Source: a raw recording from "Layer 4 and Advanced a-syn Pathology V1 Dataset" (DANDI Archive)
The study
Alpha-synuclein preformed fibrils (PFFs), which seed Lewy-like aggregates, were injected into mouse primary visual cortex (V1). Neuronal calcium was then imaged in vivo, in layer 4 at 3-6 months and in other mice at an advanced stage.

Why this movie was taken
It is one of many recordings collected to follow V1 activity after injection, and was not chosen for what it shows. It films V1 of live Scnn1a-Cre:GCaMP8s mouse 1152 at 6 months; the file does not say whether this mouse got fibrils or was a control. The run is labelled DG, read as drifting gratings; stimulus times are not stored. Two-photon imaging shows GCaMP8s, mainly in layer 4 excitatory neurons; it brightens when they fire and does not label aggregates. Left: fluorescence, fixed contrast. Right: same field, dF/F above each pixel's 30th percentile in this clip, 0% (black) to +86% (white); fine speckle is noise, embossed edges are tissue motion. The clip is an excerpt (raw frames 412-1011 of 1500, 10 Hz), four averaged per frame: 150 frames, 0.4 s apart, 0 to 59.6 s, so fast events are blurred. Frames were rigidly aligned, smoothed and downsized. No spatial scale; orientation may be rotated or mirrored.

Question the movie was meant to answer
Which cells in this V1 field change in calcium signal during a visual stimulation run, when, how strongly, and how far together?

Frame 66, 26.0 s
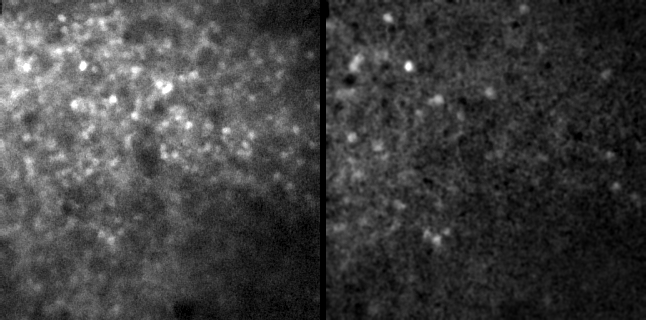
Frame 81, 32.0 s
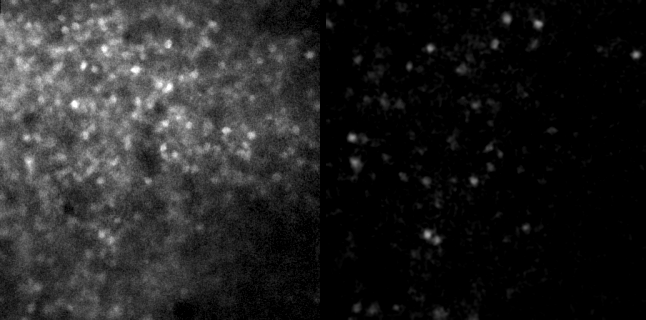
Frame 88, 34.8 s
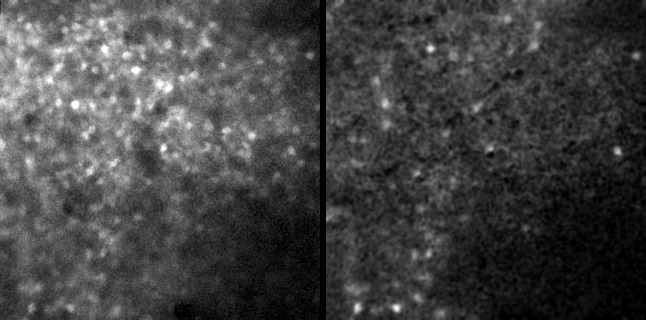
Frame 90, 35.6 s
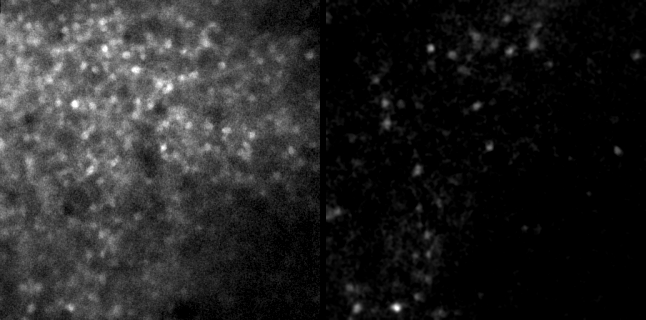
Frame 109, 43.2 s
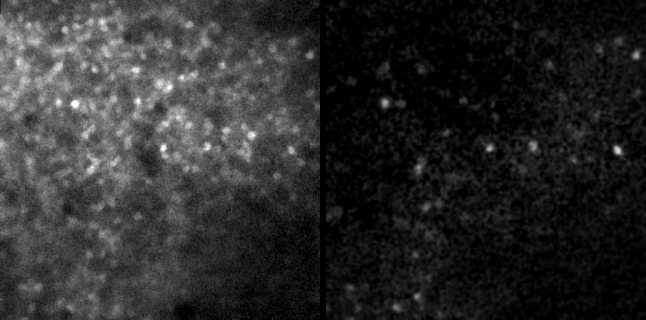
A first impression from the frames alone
Possible hidden cadence: new groups often start about 3 to 4 s apart. Seen, as onset times recorded in the notes: different cells join at 23.6, 27.2, 30.4 and 33.6 s, and again at 44.0, 47.2, 51.2, 54.4 and 57.2 s. The gaps are 2.8 to 4.0 s although the recruited cells differ. Known: a drifting-grating run changes stimulus on a fixed schedule, which would recruit differently tuned groups at regular times. Inference: the switches may be locked to an unrecorded trial clock. The onsets were picked by eye, the 35 to 43 s stretch is less clear, and the switches at 15.6 and 18.8 s do not obviously fit, so the regularity could be chance.

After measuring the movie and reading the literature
Background glow may follow a four-second clock
The suspected 3 to 4 second rhythm of newly active nerve-cell groups is not found when cells are detected automatically, but in this movie the background glow of the visual cortex rises and falls about every 4 seconds, possibly because visual stimuli came on that schedule.

The test that would settle this, comparison with a stimulus log, cannot be run, and the reader's cadence itself failed its main test.

In a grating run, differently tuned layer 4 cells should light up in turn as the stimulus changes. The first reader saw new groups joining every 3 to 4 s and suspected a hidden trial clock.

The groups are real: different cells brighten in succession around 23-35 s, and 7 of the 9 listed times carry more automatic onsets than average, though only marginally overall (p=0.065). The cadence does not survive. Across 378 onsets from 173 cells the strongest period is 2.58 s, not significant, with nothing at 3.4 s. The nine chosen times fit 3.4 s, but adding the two set aside loosens the fit (R 0.91 to 0.69). Simulated clocks recruiting ten extra cells per cycle are usually recovered, four usually not, so a weak cellular clock could hide.

A slower rhythm is visible in the diffuse background. Here whole-field brightness swings by about 10% every 4.0 s, with the same phase in all three thirds. Other runs support it only in part. Alone, 2 of 5 grating runs reach p<0.05 at 4.0 s, two are borderline and one is negative. Placed on run time, the five align (p about 0.01-0.03), but four clips happen to start at nearly the same point of a 4-s cycle, so one run carries most of the contrast with clip time; without it p is 0.08. Correcting for the four signals tried brings the overall p to about 0.05-0.1. The same mouse's spontaneous clip lacks the rhythm, though a 4% swing could have been missed.

My inference, at about 55%, is that stimulus events recur every 4.0 s and drive layer 4 neuropil together. That cause is untested. In the main movie the swing is proportional to local fluorescence, which speaks against monitor leak, but a gain cycle, axial motion and chance remain. The reader's onset times coincide with bright background (p=0.019), so haze probably helped shape the perceived cadence.

Averaging four frames should not create such a cycle, but a one-minute excerpt holds only 15 of them, which makes chance peaks easy.

Even if correct, this is expected physiology: grating-driven neuropil responses, more reliable than those of nearby cells, are published for mouse V1 (PMC5519560). The record gives no stimulus times, no source paper was found and injection status is unknown, so nothing here bears on alpha-synuclein. What remains is a candidate 4-s interval to check against the stimulus log.

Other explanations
1. Chance plus selection in the eye-picked onsets. FOR: no matching automatic peak; adding the two discarded times weakens the fit. AGAINST: p=0.012 for the nine chosen times. About 70% for the exact 3.3-3.4 s cadence; compatible with the best explanation.
2. Spontaneous slow fluctuation, with cross-run alignment by chance. FOR: 2 of 5 runs significant alone; alignment leans on one run. AGAINST: steady phase in the main movie and overall p=0.01-0.03. About 25%.
3. A 3.1-3.4 s trial clock. FOR: rec_16239199 3.12 s (p=0.002); rec_16239140 3.18 s (not significant). AGAINST: absent in the main movie. About 8%.
4. Laser or detector gain cycle tied to acquisition start. FOR: brightness change is nearly proportional to fluorescence. AGAINST: not seen in the single spontaneous clip. About 7%.
5. Motion, focus or breathing. FOR: some 4-s power in residual shift of the main movie (P=3.3-3.4). AGAINST: residual shift 0.15-0.19 px SD, correlation 0.27 and -0.20 with brightness. Axial motion cannot be tested. About 5%; breathing aliased by 10-Hz sampling cannot be tested either.
6. Additive monitor light. FOR: positive intercepts (1.3-2.4% of F) in three other DG runs. AGAINST: intercept about zero in the main movie, -2.2% in rec_16238762. A minor share is possible.
7. Processing. Averaging four frames and rigid alignment should not create a 10-frame cycle, and codec effects of 10% are implausible (inference), but with four similar clip starts a clip-locked artefact is not excluded by phase alone. Excerpting limits each run to 15 cycles, which makes chance peaks easy.

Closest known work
Nearest: PMC5519560 (passages read): moving gratings in mouse V1 drive neuropil calcium more reliably than nearby cell bodies, coherently over at least 200 um. Same: a rhythm clearer in background than in cells during a grating run. Differs: layer 2/3, OGB/GCaMP6s, known stimulus times, 0.5-0.6 s gratings with 1.5 s gaps. Left as new: only a candidate 4-s interval for these files.
PMC7092962 (passages read): nearly all layer 4 cells respond to gratings; 6.5 s stimuli, 13 s blanks. Same: layer and stimulus class. Differs: timing; no pathology.
PMC8643497 (passages read): cortical imaging after striatal alpha-synuclein seeding; passages found describe no grating timing.
PMC11507930 (passages read): imaging of inclusion-bearing cortical neurons, not grating responses.

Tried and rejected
- A first null that shuffled cells independently gave p about 0 in several movies because it ignores population-wide bursting; replaced by AR(2) and circular-shift nulls.
- Population decorrelation and a decay-corrected drive signal showed no convincing 4-s or 3.4-s clock. Coherent 7-8 s peaks (decorrelation p=0.06; drive p=0.014 at the edge of the searched range; drive at 4.0 s p=0.031) were not pursued.
- A uniform null for the reader's times printed p=0.0 in 2,000 draws but is too lenient, because eye-picked onsets have a minimum spacing (a check against).
- The claim that clip-time against run-time alignment is decisive was dropped after a check.
- Full 1500 raw frames and stimulus log were not available.

